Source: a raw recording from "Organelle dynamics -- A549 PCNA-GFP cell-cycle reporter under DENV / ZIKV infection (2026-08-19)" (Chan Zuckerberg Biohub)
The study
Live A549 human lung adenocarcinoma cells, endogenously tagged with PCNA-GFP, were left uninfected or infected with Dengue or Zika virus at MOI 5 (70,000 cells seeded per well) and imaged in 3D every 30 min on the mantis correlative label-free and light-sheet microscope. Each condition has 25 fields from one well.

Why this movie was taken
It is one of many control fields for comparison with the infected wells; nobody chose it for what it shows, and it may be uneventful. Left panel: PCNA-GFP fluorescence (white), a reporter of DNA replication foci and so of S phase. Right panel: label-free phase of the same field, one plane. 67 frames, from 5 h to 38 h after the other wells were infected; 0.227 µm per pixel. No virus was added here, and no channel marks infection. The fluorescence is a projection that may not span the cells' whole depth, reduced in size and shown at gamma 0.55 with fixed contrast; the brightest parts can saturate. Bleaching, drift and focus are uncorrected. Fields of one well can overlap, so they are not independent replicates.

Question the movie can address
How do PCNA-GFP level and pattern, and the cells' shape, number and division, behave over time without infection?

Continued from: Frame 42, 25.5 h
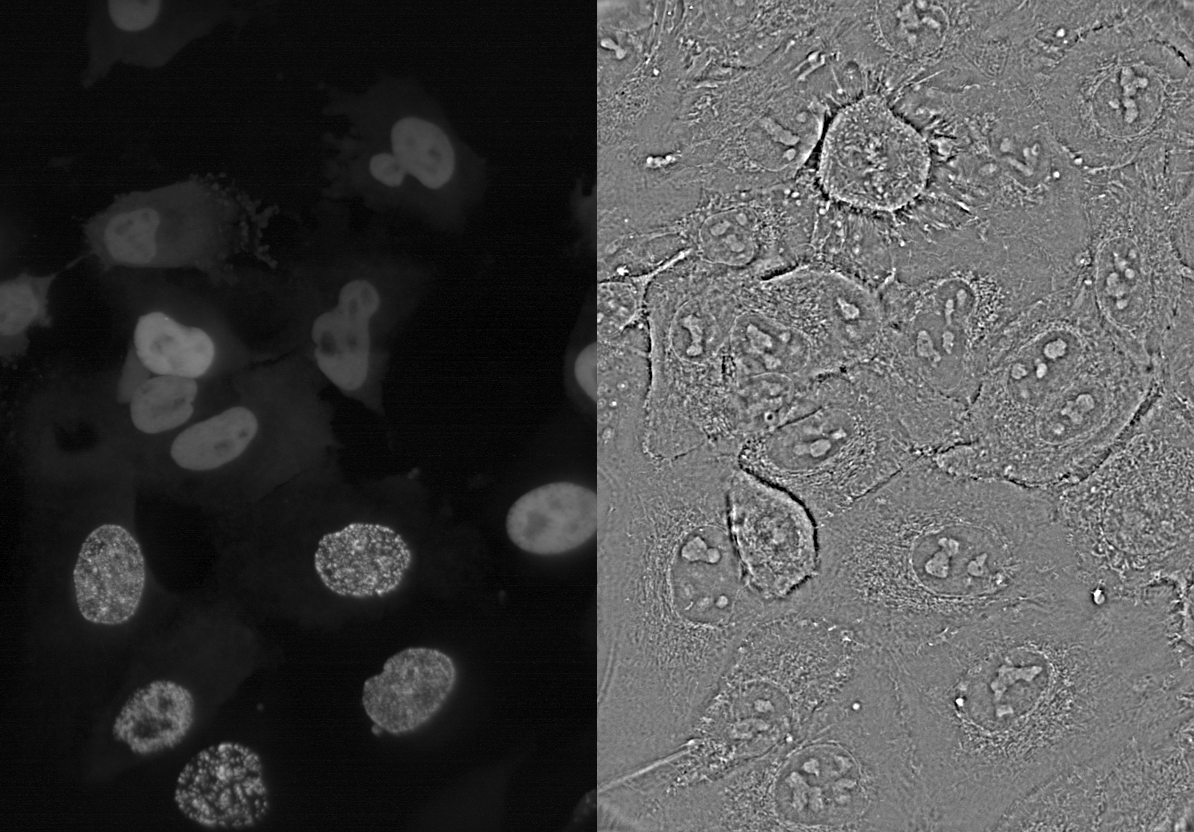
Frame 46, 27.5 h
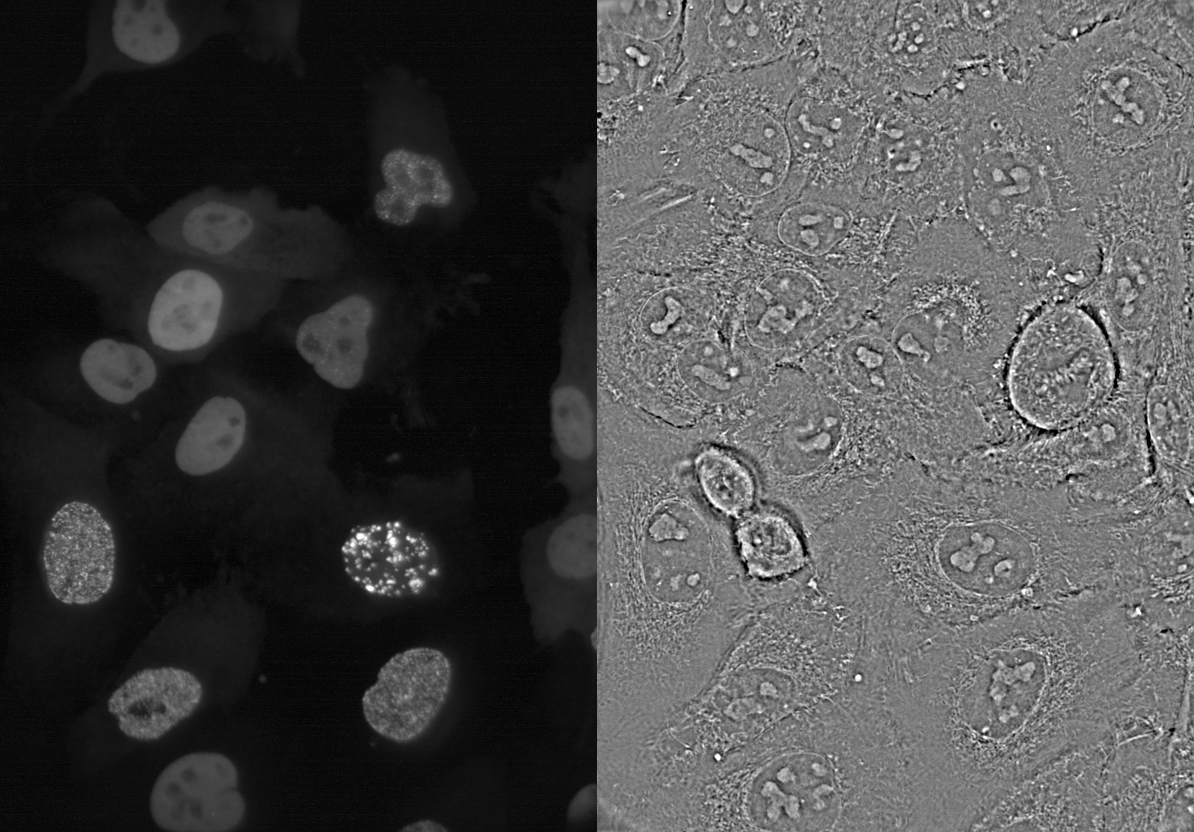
The small contracted PCNA-negative cell divides, rounding fully by 26.5 h and forming two compact cells by 27.0 h. Why it stayed contracted for hours beforehand is unclear. The far-side cell confirms its suspected prophase: PCNA fills the rounded cell at 26.0 h and returns to two nuclei by 26.5 h. The large upper cell also divides, with daughter nuclei and nucleoli evident by 27.0 h. At 27.5 h another PCNA-negative cell is rounded around a central band, probably a metaphase plate.

The lobed cell's upper daughter enters S at 27.5 h, about 10.5 h after division, and its sister shows faint specks, possibly joining it. Their G1 is like that of the edge and lower cells' daughters, so it is not specially long for this field. The upper lobe that looked nearly separate broadens its link to the rest of the nucleus, so it was probably never detached.

The central cell's two nuclei move well apart, so that division made two cells; both stay smooth. The bottom nucleus releases its late-S foci between 26.0 and 27.0 h, entering G2 after at least 13.5 h of S, while the nucleus right of centre consolidates PCNA into large late-S clusters.

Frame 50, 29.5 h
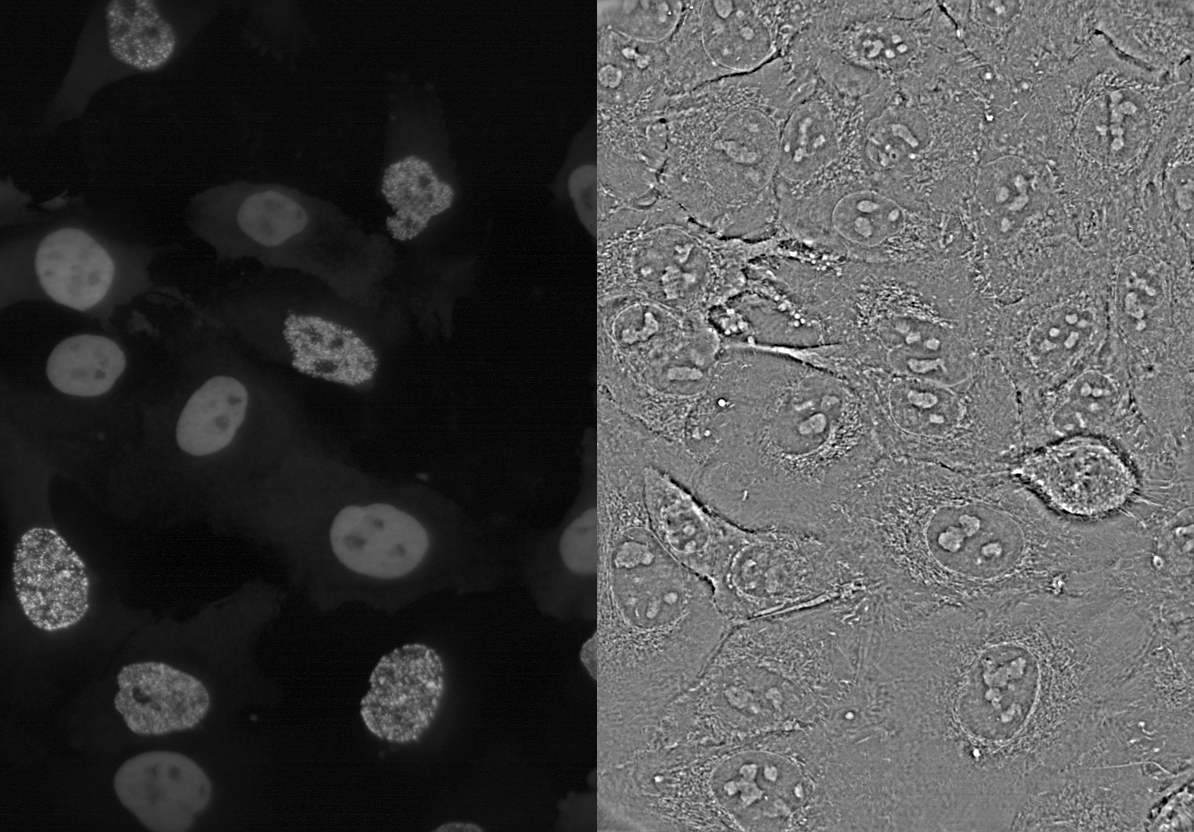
The lobed cell's daughters are both replicating now: the sister's faint specks become dense foci across its nucleus by 28.0 h, within about 30 min of the other. After more than 10 h of G1 these sisters are still matched, like the first pair, which suggests that sisters inherit a shared state setting the time of S entry. A top-edge nucleus, smooth at 29.0 h, also shows foci at 29.5 h.

The nucleus right of centre releases its large late-S clusters within 30 min, loses its last specks by 29.0 h and is now in G2. It began replicating at about 11.5 h, so its S phase took some 16 h. The left-hand nucleus coarsens its fine foci as it advances through S.

The PCNA-negative metaphase cell divides by 28.0 h, with nucleoli visible in both daughters by 28.5 h. A cell just below them loses its nucleoli at about 29.0 h and rounds on retraction fibres by 29.5 h, probably entering mitosis. The compact pair flattens.

The bright, smooth-nucleus cell at upper left, in G2 for about 4 to 5 h, moves away from its neighbours and a small gap opens, crossed by thin strands, probably residual adhesions.

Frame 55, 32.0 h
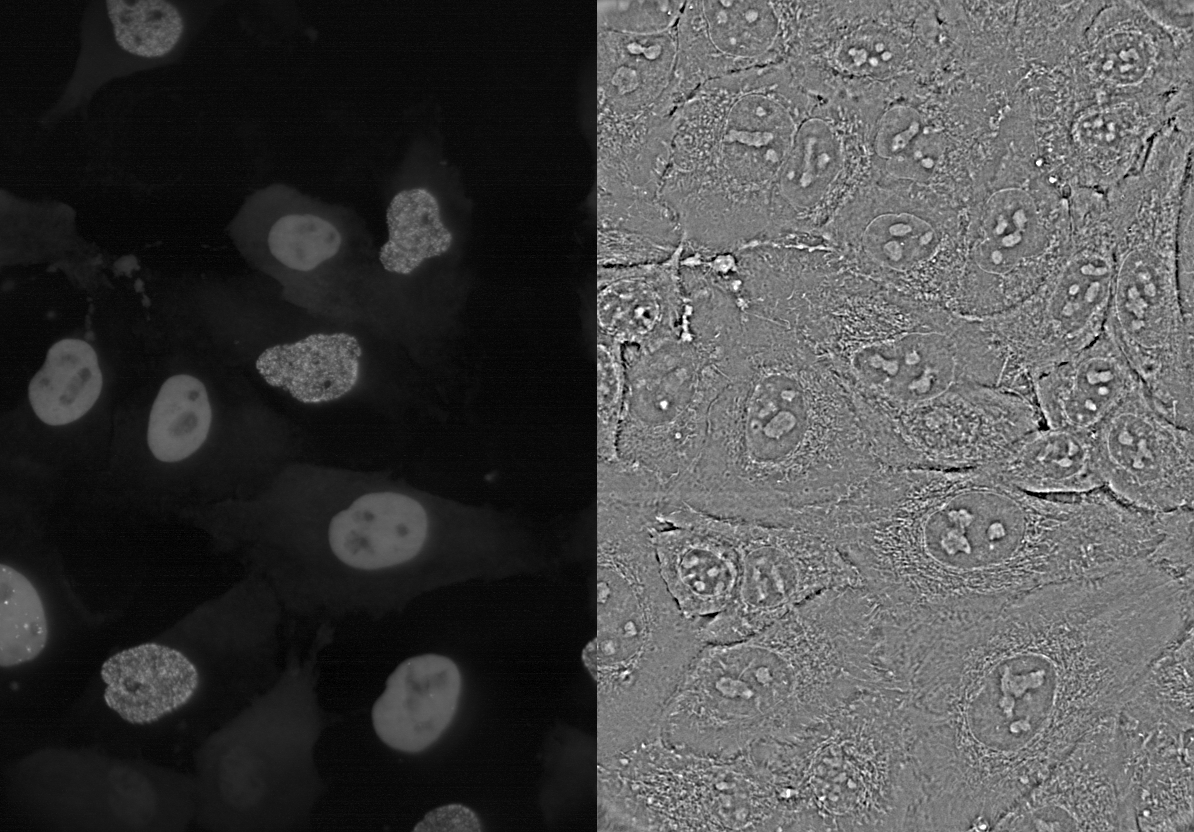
The first mitotic cell's two daughters finish replication within about half an hour of each other, 14 to 14.5 h after they began it together. The lower-right one, which carried the micronucleus-like body, coarsens its foci by 30.5 h, is reduced to scattered sites over brightening nucleoplasm at 31.0 h and is smooth at 31.5 h, consistent with G2. Its sister, the left-edge nucleus, builds large late-S clusters until 31.5 h, then keeps only a few specks at 32.0 h. The sisters thus stayed in step through S as well as at its start. The lobed cell's daughters stay densely speckled, so both remain in S phase.

The bottom G2 cell divides: its PCNA fills a broad, incompletely rounded cell on retraction fibres at 31.0 h, and two daughters form by 31.5 h, with faint nuclear PCNA by 32.0 h. Its foci had cleared by 27.0 h, so its G2 lasted about 4 h.

Three PCNA-negative cells also divide: the rounded one by 30.0 h, confirming the suspected mitosis, then one at upper right, with a metaphase plate at 31.0 h, and one at the left edge. The bright upper-left cell migrates out of view, its trailing process drawn into faint, beaded PCNA-positive strands as neighbours close the gap.

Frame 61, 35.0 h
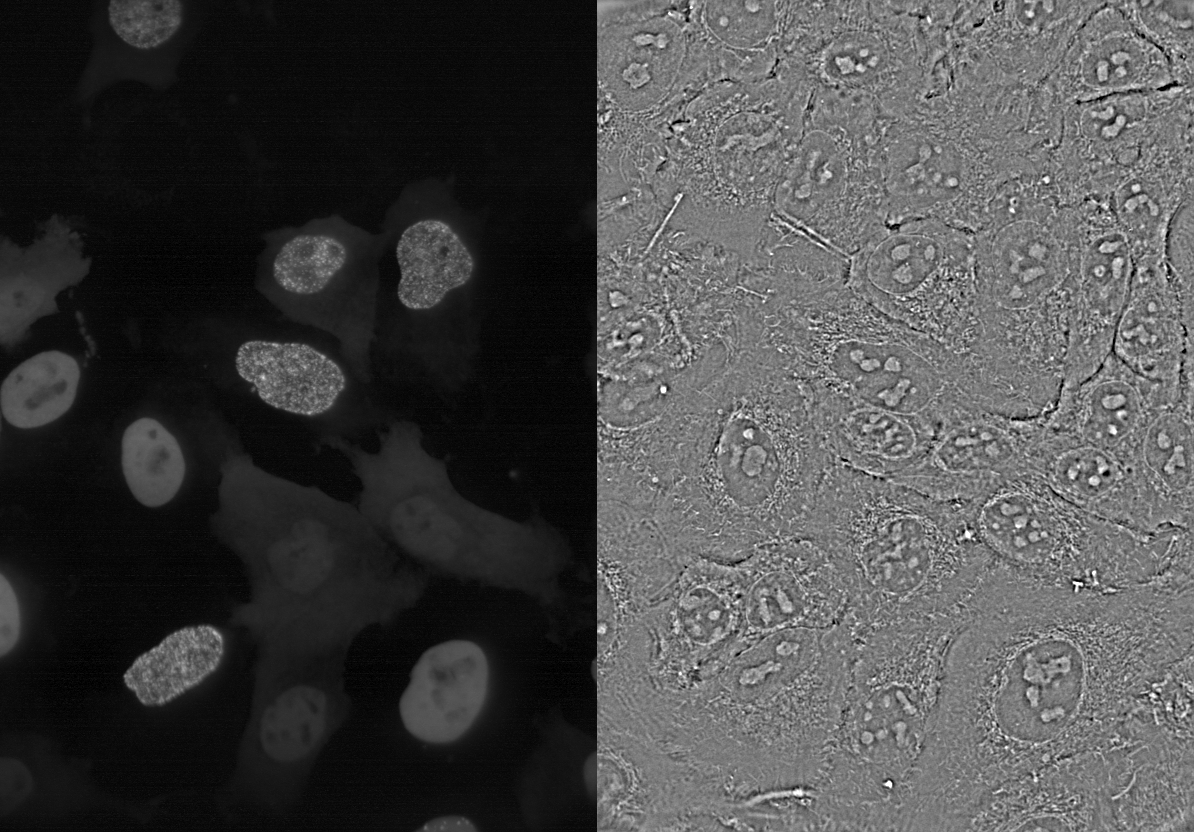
The right-of-centre G2 cell passes through mitosis, about 3.5 to 4 h after its last replication specks. Its PCNA is nuclear at 32.5 h and fills the cell by 33.0 h, as the envelope breaks down. A thin line excluding PCNA crosses the cell at 33.5 h, probably the metaphase plate. By 34.0 h two blebbing daughters have formed, and they spread and re-import PCNA from 34.5 h. Two PCNA-negative cells divide too: a neighbour with a plate-like band at 32.5 h and two cells by 33.0 h, and one at upper right with a plate at 33.0 h.

The small upper-central nucleus is smooth through 34.5 h and dense with foci at 35.0 h, marking S entry. It is the inner daughter of the gap-side cell that divided at 24.5 h, giving a G1 of about 10.5 h. The left-edge nucleus loses its last specks by 32.5 h, entering G2. Both daughters of the lobed cell remain in S after about 7 h. One daughter of the bottom cell enlarges a focus-free nucleus, consistent with G1.

Where the bright upper-left cell left the field, its PCNA-positive strands fill back into spreading cytoplasm at 33.5 to 34.0 h, followed by a cell with only faint nuclear PCNA. It is probably a daughter of that cell, which would then have divided out of view.

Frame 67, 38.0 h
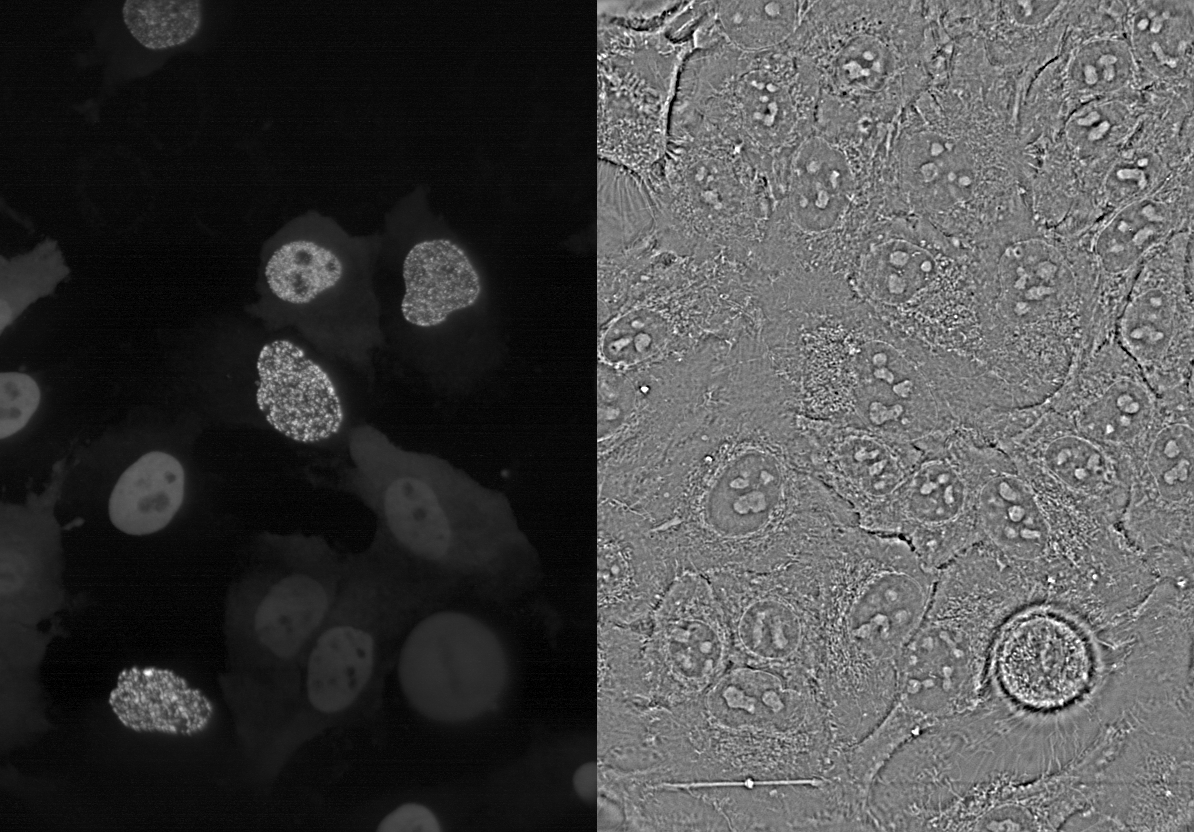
The first mitotic cell's two daughters complete a full cycle and divide within about 1 h of each other. The left-edge sister rounds with dispersed PCNA at 37.0 h and is two blebbing, spreading cells by 37.5 h; one shows faint nuclear PCNA by 38.0 h. The lower-right sister's PCNA is still nuclear at 37.5 h, although its nucleoli have faded in phase. By 38.0 h PCNA fills a sphere on retraction fibres, with a faint central band that may be aligning chromosomes. Envelope breakdown came about 6.5 h after its S-phase foci cleared, a long G2 like the lobed cell's, against 4.5 to 5 h in its sister. From their own birth at 12.0 to 12.5 h the cycle took about 25 to 26 h: roughly 5 h of G1, 14 h of S and the rest G2. A PCNA-negative upper-left cell contracts at 36.0 h and probably divides, with two nucleolus-bearing nuclei there by 38.0 h.

The central and lower-left S-phase nuclei resolve dense foci into coarser ones, suggesting mid S heading toward late. The small upper-central nucleus keeps its foci, confirming S entry. The right-of-centre cell's daughters concentrate PCNA in smooth nuclei, as in G1. The central cell's daughters, born at 22.0 h, are still smooth after 16 h: a very long G1, or exit from the cycle.

Uninfected cells are thus still replicating and dividing asynchronously at 38 h.

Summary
PCNA-GFP follows each tagged cell around the cycle. It is smooth in G1, gathers on replicating DNA in S phase, disperses again in G2, and floods the cell when the nuclear envelope breaks down. At 5.0 h the tagged cells were already out of step, with fine foci, coarser foci and smooth nuclei side by side. The large cell by the gap cleared its late foci by 8.0-9.5 h, lost its envelope at 11.5 h and was two cells by 12.5 h. Its two daughters entered S together at 17.0-17.5 h, finished at 31.5-32.5 h and entered mitosis at 37.0 and 38.0 h, a whole cycle of about 25-26 h. The lobed cell divided at 16.0-17.0 h, and its daughters replicated only from 27.5-28.0 h. The central oval cell replicated for at least 11.5 h and divided at 21.0-22.0 h; its daughters were still smooth at 38.0 h. Cells without visible PCNA-GFP divided too. As cells multiplied and spread, the sheet filled the gap by about 26 h. At 38.0 h some nuclei were replicating while another cell was in mitosis, and no clear death was seen.

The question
Partly answered. Pattern and division are clear. S phases seen from start to finish lasted about 14-16 h. Foci coarsen through S, then clear, often largely within 30-60 min (7.5-8.0, 20.5-21.0, 23.5-24.0 h). Envelope breakdown follows in about 1.5-5 h, or 6.5-7 h in two cells (16.0 and 38.0 h). Cells round, bleb, divide and re-spread. Nuclear PCNA dims at mitosis and recovers by re-import, but level over time is not measurable here because of gamma, saturation, uncorrected bleaching and focus. Visible nuclei rise from roughly 20 to 35, though migration across the edges prevents an exact count. One field gives no infected comparison.

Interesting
1. Sisters keep time together, while G1 differs between families: about 5 h in the first pair, 9.5-10.5 h in four other families, and over 16 h without S entry in the central pair. Mothers may pass on CDK2, p21 or growth-signalling state; in RPE1 cells p21 levels and G1 length correlate between sisters [PMC5364389]. Timing is fairly secure, but only three families had both sisters followed. Track many pairs with a CDK2 sensor and p21 reporter.

2. S phase is long: 14-16 h here, against means of 7.6-10.1 h in three other human cell types [PMC6423720]. Two other control fields of this well gave several similar or longer runs by automatic tracking. A549 biology, the tag or repeated light exposure could each cause this. The length is secure, the cause unknown. Compare untagged and less-illuminated cells before blaming a virus for slow replication.

3. One first-pair daughter carried a PCNA-containing body, probably a micronucleus, from about 2 h after its birth, and had a long G2 (6.5 h against 4.5-5 h in its sister). The lobed cell also had a long G2. Damaged or mis-segregated DNA could delay mitosis, but two cells prove nothing. Image lamin, 53BP1 and chromosomes across lineages.

4. Many dividing cells lack visible PCNA-GFP, one even when rounded, suggesting a mixed edited population, although silencing or low expression is possible. I am fairly sure they are dim, but not why. Sort by GFP, genotype the tag and stain total PCNA. If they are untagged, counts based on PCNA-GFP miss part of each well.

